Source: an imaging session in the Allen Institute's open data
# Strong gratings quiet most inhibitory neurons in a resting mouse's visual cortex

A strong visual stimulus might be expected to make the inhibitory neurons of visual cortex work harder. In this mouse most of them did the opposite. Of 572 inhibitory cells in the upper 350 µm of primary visual cortex, 73% were suppressed by high-contrast drifting gratings and only 10% were excited. The population was busiest, on average, when the gratings paused.

The excited minority came in two kinds, one preferring slow drift and one fast. The fast kind lay only below 200 µm, and its tuning was nearly a mirror image of the suppression of the majority. A grating therefore did more than turn inhibition up or down. It shifted activity from a large, continuously active population to a few dozen cells, and its speed decided which ones.

## The circuit and the experiment

Other work divides cortical inhibitory neurons into a few families. Parvalbumin (PV) cells inhibit the cell bodies of excitatory neurons. Somatostatin (SST) cells inhibit dendrites, and also other inhibitory cells. VIP cells mainly inhibit SST cells. Neurogliaform cells, common in layer 1, give slow inhibition to the tips of dendrites. Because the families inhibit one another, recruiting one can silence the next.

Here a six-month-old male mouse expressed the calcium indicator jGCaMP8s in inhibitory neurons of all families. Eight planes, 400 µm wide and 30 to 352 µm deep, were each imaged 9.5 times a second, covering roughly layer 1 to upper layer 4. Activity is given as ΔF/F, the fractional change in a cell's fluorescence. No cell's family is known, so every identity offered below is a guess.

The mouse had no task. For an hour it saw 1,093 gratings, each lasting 2 s and followed by a 1 s gap. Their stripes repeated every 25° and drifted in one of eight directions. Two blocks varied contrast from 5 to 80% at a drift rate of 1 Hz (one stripe cycle per second). Two varied drift rate from 1 to 15 Hz at 80% contrast. "Strong" below means 80% contrast. On 27 occasions a grating was left out, giving a blank trial, and midway came six minutes without gratings, presumably on a grey screen. The mouse twitched and shuffled on its wheel but hardly ran, exceeding 5 cm/s for less than 1% of the time.

The logged stimulus times were 20 s early and were corrected from the cells' responses. Which of the listed contrasts and rates each grating had was also inferred. Some cells followed the 1 and 2 Hz stripes cycle by cycle, which confirms those labels; the faster ones rest mainly on an assumed ascending order.

## Three cells in four are suppressed

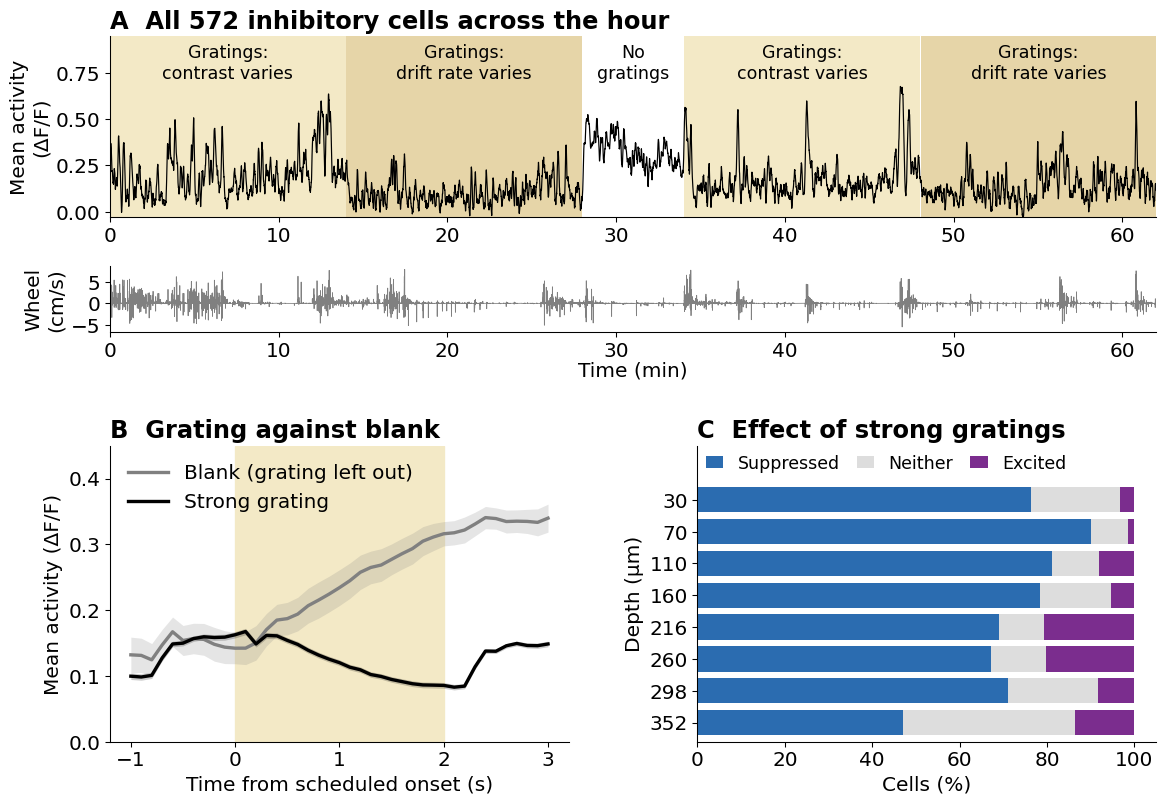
In the second half of a strong grating, mean activity was 0.10 ΔF/F, against 0.28 at the same moment of a blank trial. The drop was significant in 416 cells, while 56 rose. Shuffling gratings and blanks never yielded more than one suppressed cell. Suppression reached every depth, from 90% of cells at 70 µm to 47% at 352 µm. Its reach depended on the stimulus: 24% of cells at 5% contrast, about half for a strong 1 Hz grating, and 83% at 8 Hz.

The one-second gaps were too short for recovery. When a grating was left out, activity kept climbing until about 3 s after the last one had ended. The apparent baseline between gratings was thus already a suppressed state.

Movement does not explain this. The mouse moved as much in blank trials as in grating trials, and 382 cells were suppressed in still trials alone. Nor does light from the surrounding mesh of axons and dendrites, the neuropil. The count was 496 with no neuropil correction and 380 with the neuropil subtracted in full. The number of excited cells is less secure, ranging from 22 to 71 between those extremes. Each cell's effect was similar in the two halves of the session (correlation 0.87), although far fewer cells reached significance in the second half, which had only 12 blanks.

Part of this is familiar. High-contrast gratings suppress VIP cells and excite SST cells (Millman et al., 2020, eLife, PMC7591255). But a survey of molecularly identified inhibitory cells found most families predominantly excited, and responsive PV and SST cells almost always so (Bugeon et al., 2022, Nature, PMC9279161). A share of 73% seems too large for VIP and layer 1 cells alone, so PV cells may be among the suppressed.

Timing may explain part of the disagreement. That survey used 2 Hz gratings lasting 0.5 s and at most 60° across. Here, measured against the already suppressed moment before onset, the first half-second of a 2 Hz grating raised about as many cells as it lowered (79 and 84). At 1 Hz it raised far more (200 against 23). At 8 Hz the decline began within 0.2 s, but fluorescence kept falling for well over a second, probably because calcium clears slowly. Brief, slow gratings would have revealed little of the suppression.

## The excited cells divide into slow and fast

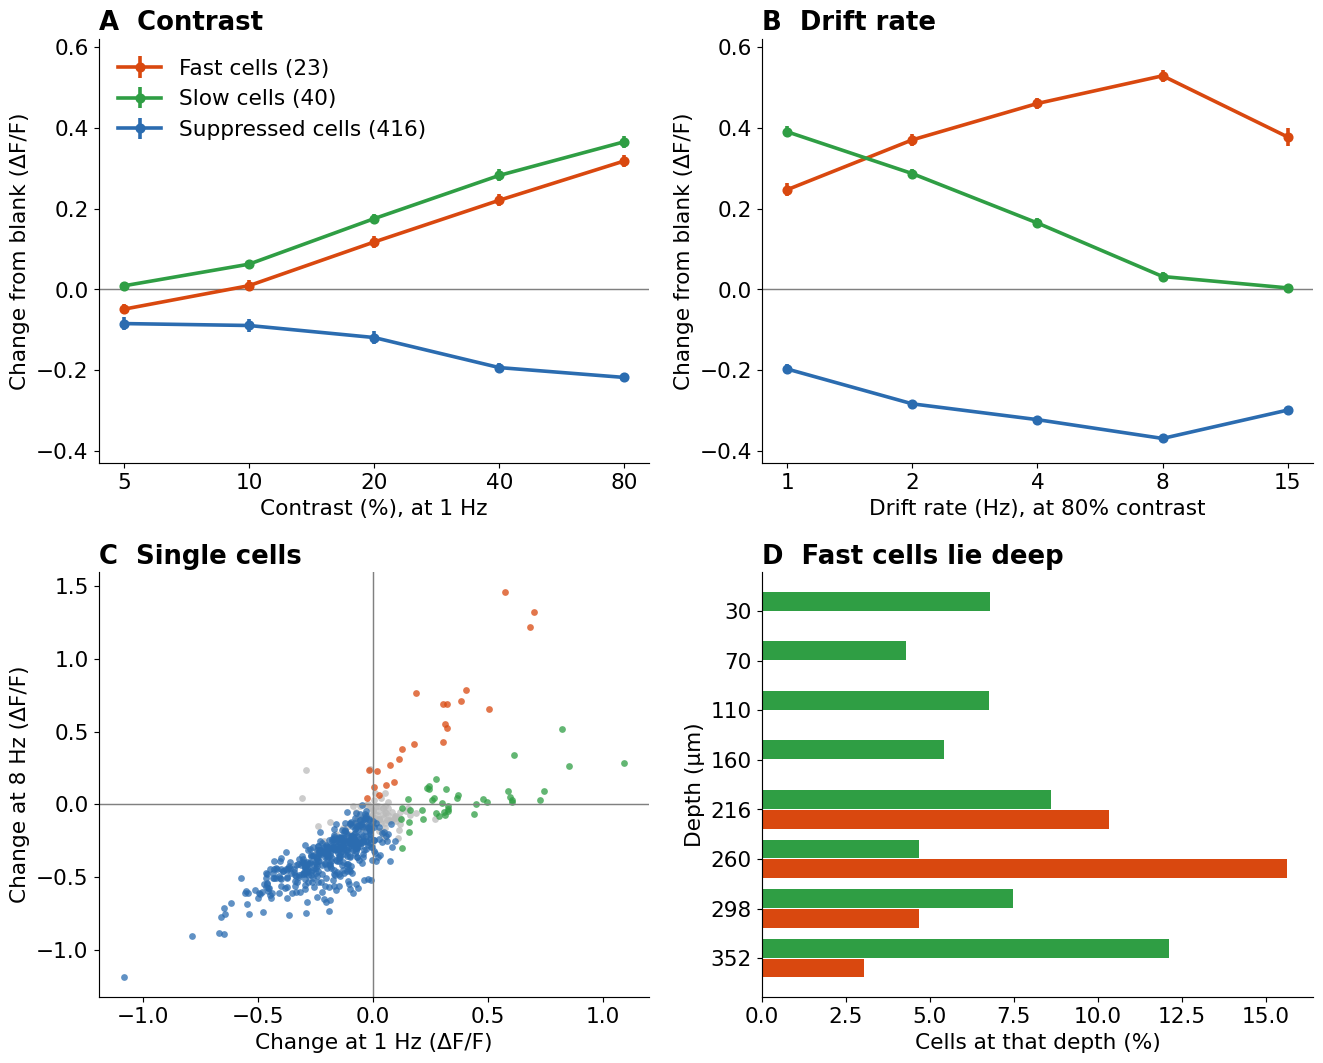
Sixty-three cells were clearly excited at one drift rate or more. Forty "slow" cells preferred 1 or 2 Hz. Their response fell from 0.39 ΔF/F above blank at 1 Hz to 0.03 at 8 Hz. Twenty-three "fast" cells preferred 4 Hz or more, rising from 0.25 at 1 Hz to 0.53 at 8 Hz and easing to 0.38 at 15 Hz. Across two blocks that began 34 minutes apart, 62 of the 63 kept their category. Both groups grew steadily with contrast, so slow gratings alone would hardly have told them apart.

They also lived in different places. Slow cells occurred at every depth. Fast cells made up 23 of the 295 cells below 200 µm and none of the 277 above, and 16 of them sat in the planes at 216 and 260 µm. Slow cells were the more selective for orientation, with a median index of 0.21 against 0.11, on a scale where 0 is indifferent and 1 is exclusive.

Subtracting a dimming neuropil can make a cell look excited. This matters for the fast group, because at 8 Hz the neuropil dimmed twice as much below 200 µm as above. Without any correction, 30 of the 40 slow cells but only 10 of the 23 fast cells still rose significantly. Those ten peaked at 8 Hz too, and all lay at 216 or 260 µm. The fast group is real, but its size is uncertain.

Rising contrast responses and weak orientation tuning would suit SST cells, which respond well to large stimuli. The two groups could be SST subtypes that sample different excitatory inputs. Some of the fast cells could equally be PV cells, and the few slow cells in layer 1 are unlikely to be either.

## Suppression mirrors the fast cells, but only on average

The suppressed majority shared a common tuning. Its activity fell by 0.20 ΔF/F at 1 Hz, by 0.37 at 8 Hz and by 0.30 at 15 Hz. In 343 of the 416 cells the deepest suppression came at 8 Hz, just where the fast cells peaked. Across all 80 stimulus conditions, the majority's activity correlated at −0.83 with that of the fast cells, or −0.41 without neuropil correction. The slow cells opposed the majority as contrast varied (−0.68) but moved with it as drift rate varied (0.69). Only the fast cells mirrored it in both respects.

As a whole the suppression barely depended on direction, ranging only from 0.25 to 0.30. Individual cells still had their biases. Their joint pattern identified the direction in 57% of held-out trials, where chance is 12.5%.

The tempting reading is that a few deep cells inhibit the rest. Two results count against its simplest form. First, on repeats of the same strong grating, a bigger response in the fast cells did not generally bring deeper suppression (correlation 0.06). A negative link appeared for fast gratings in still trials (−0.27), but it vanished in uncorrected fluorescence. Second, without gratings the two populations rose and fell together (0.42).

Shared excitation could be hiding a real inhibitory connection. Alternatively, large fast gratings may lower the firing of local excitatory neurons, so that most inhibitory cells lose their drive. Excitatory neurons were not recorded, and the two accounts remain open.

## Suppression outlasts the grating, and recovery stalls after slow ones

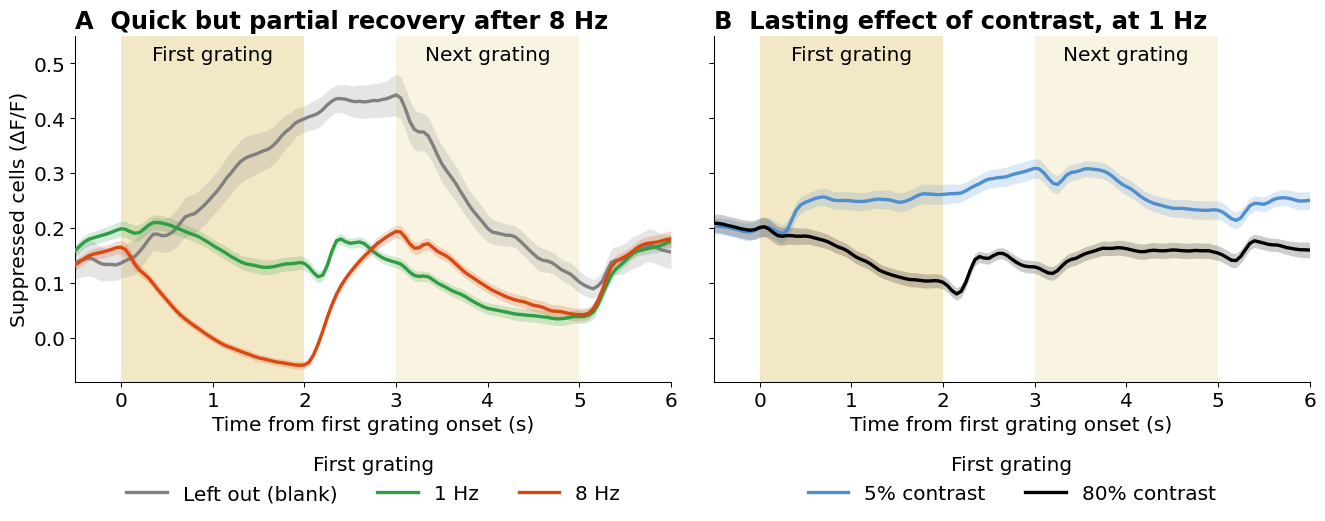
The deepest suppression lifted quickly at first. Within a second of the end of an 8 Hz grating, the suppressed cells regained 0.22 ΔF/F. After a 1 Hz grating they flickered briefly upward and sank again, a net gain below 0.02. Since the same cells could rise quickly, a sluggish indicator is an unlikely cause of this stall.

Neither recovery was complete. When the next grating was due, the cells stood at 0.18 after 8 Hz and 0.14 after 1 Hz, against 0.42 after a blank. The extra deficit left by the slow grating was modest, reaching 0.07 in the first half of the next grating and shrinking to 0.03 in its second half.

Contrast left a larger mark than drift rate. After a 1 Hz grating of 80% contrast, compared with 5%, the suppressed cells were 0.16 ΔF/F lower when the next grating began and 0.09 lower during its second half. They were still 0.08 lower 4 s after the original grating had ended, and the effect was gone by 7 s. These estimates allow for movement and for the intervening gratings, and each is uncertain by about 0.02. Conversely, after a blank trial these cells stayed 0.11 higher than usual through the next strong grating. Leftover calcium, which took about 0.8 s to fall by two thirds, probably accounts for part of this carry-over.

The excited cells showed little of this memory. Their sustained responses did not change detectably with the previous contrast or after a blank. Their inferred firing also fell back when a grating ended, so they do not appear to hold the majority down during the gap.

Two processes may therefore be at work. One starts to lift as soon as the motion stops. A slower one follows strong gratings at every rate, and is somewhat greater after slow ones. The second might be adaptation of the excitatory input or slow GABA-B inhibition. Slow stripes could also leave more of an afterimage in the retina. None of these was tested.

## Without gratings, activity is dense and shared

In the six-minute pause, mean activity was 0.33 ΔF/F, against 0.10 to 0.21 in the four grating blocks. Yet the wheel moved during only 4% of the pause, compared with 15% of the remaining time. Activity drifted down from 0.41 in the first minute to 0.26 in the last, but stayed above every block average. The mouse may have grown drowsy, or a rebound from long stimulation may have been fading. The 25 s before the very first grating showed no such high level (0.09), although the baseline is least certain there.

Activity in the pause was far from sparse. At a typical moment 41% of cells stood clearly above their own floor, compared with 9% during an 8 Hz grating. The most active tenth of cells carried 25% of the total in the pause and 41% during that grating. Large single events were uncommon: the median cell had three a minute, about 1.2 s wide and 0.7 ΔF/F high. They rode on a raised, wavering level, as expected of neurons that fire continuously. These figures depend on thresholds and are not spike counts.

The cells fluctuated loosely together. With slow drift set aside, pairs correlated at 0.14 on average, falling from 0.20 within 60 µm to 0.11 beyond 300 µm. One common fluctuation held 17% of the variance and moved 97% of cells in the same direction, including most of those that gratings excited.

Pairs that fluctuated together in the pause also did so from trial to trial during gratings. The two patterns correlated at 0.61, close to the 0.70 between the two halves of the pause itself. Similarity of stimulus tuning predicted the resting pattern much less well (0.29). The same background inputs therefore seem to operate in both conditions, and the opposition between excited and suppressed cells is something the stimulus adds.

## Movement sorts the cells in a different way

Even this mouse's small movements mattered. Activity rose with wheel movement in 401 cells (70%) and fell in 57 (10%), or about half that many without neuropil correction. The cells that fell were mostly superficial, making up 17% of cells above 200 µm and 3% below. A cell's relation to movement was stable between halves of the session (0.86), but said nothing about how gratings affected it (−0.05).

Movement lifted activity without evidently weakening the suppression. During strong gratings the suppressed cells averaged 0.04 ΔF/F when the mouse was still and 0.15 when it moved. In blank trials they averaged 0.30 when it was still and about 0.45 in the few with movement, so the two influences roughly added. The movement pattern also showed through in the nearly motionless pause, where the second-largest shared fluctuation ranked cells much as movement did (0.70).

That suggests an internal arousal signal, of which wheel movement is one outward sign. It fits the finding of Bugeon and colleagues that brain state distinguishes fine subtypes of inhibitory cells, whereas visual responses differ only between broad families. No pupil measurement was available to confirm it.

## A layer 1 group pulses together, and gratings mute it

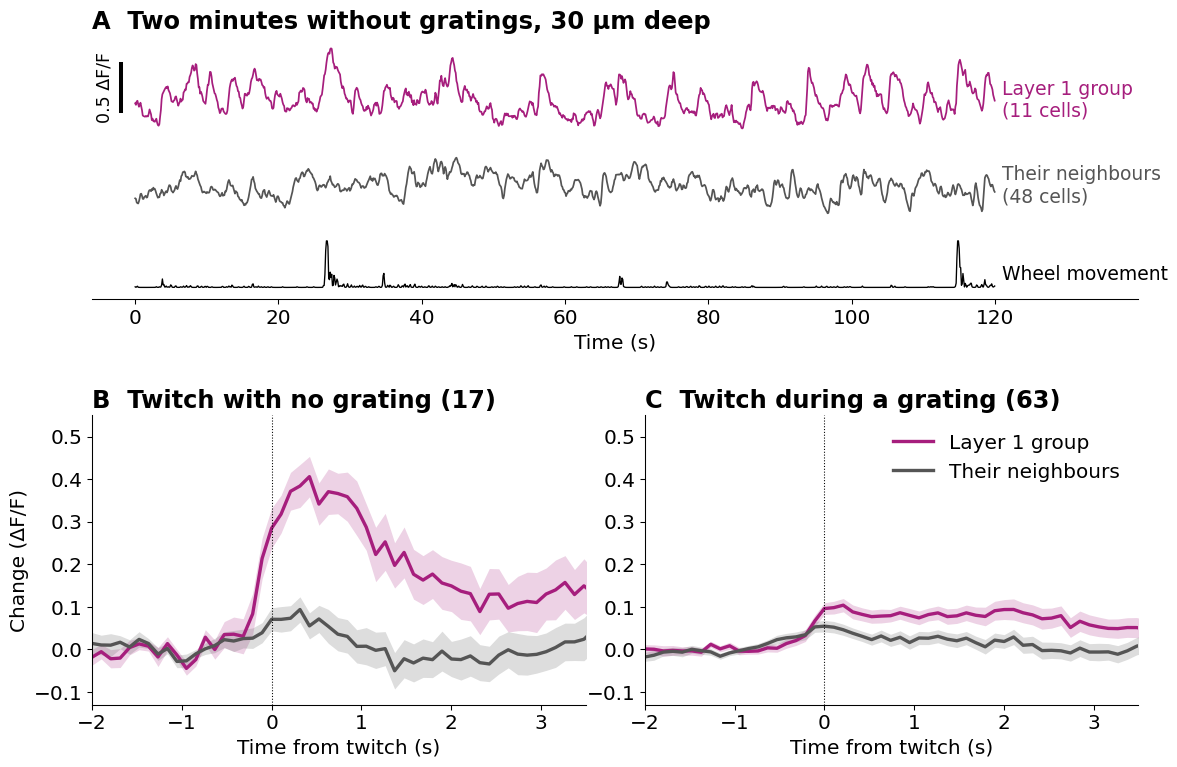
Eleven of the 59 cells at 30 µm formed a group, scattered over 360 µm among the others. In the pause they correlated at 0.51 with each other and at 0.11 with their neighbours. They produced 59 joint pulses, about 1.6 s wide and typically 5 s apart, with irregular spacing. The group was picked out for its correlation, but it also held together in the separate grating trials (0.54 within, 0.31 with neighbours). Such grouping was common: three other sets of 7 to 13 cells in this plane were just as tightly correlated, as were sets at most other depths.

What set these eleven apart from their neighbours was their sensitivity to twitches, isolated wheel movements lasting about 0.4 s. In the pause a twitch raised them by 0.36 ΔF/F, against 0.07 in their neighbours and no more than 0.08 in any of the other three sets. During gratings of 40 or 80% contrast their response shrank to 0.09, even though those twitches were larger. The pause supplied only 17 twitches, so the ratio is approximate.

Displacement of the brain is a poor explanation. The response outlasted the twitch, largely spared cells in the same image, and depended on the screen. Only about a third of the pulses coincided with a twitch, against 13% by chance. The rest may reflect movements or arousal changes that the wheel missed.

My guess is that these are a subset of neurogliaform cells sharing a long-range or neuromodulatory input. In auditory cortex, SST cells suppress layer 1 neurons carrying the neurogliaform marker NDNF as stimuli grow stronger, and silencing SST output reverses this (Abs et al., 2018, Neuron, PMC6226614). The same arrangement here would let a strong visual stimulus shut an arousal signal out of this part of layer 1.

## What this adds up to

In this one resting mouse, most inhibitory neurons of upper visual cortex grew more active when gratings paused and when the animal moved. Strong gratings lowered their activity, most deeply at 8 Hz and for seconds afterwards, while recruiting a small set of cells chosen by drift rate. Fewer active inhibitory cells need not mean less inhibition, because a few strongly driven cells may have powerful synapses. The results do suggest that its source changes when a stimulus appears. Whether the same holds in a running mouse, or for small or natural stimuli, this session cannot say.

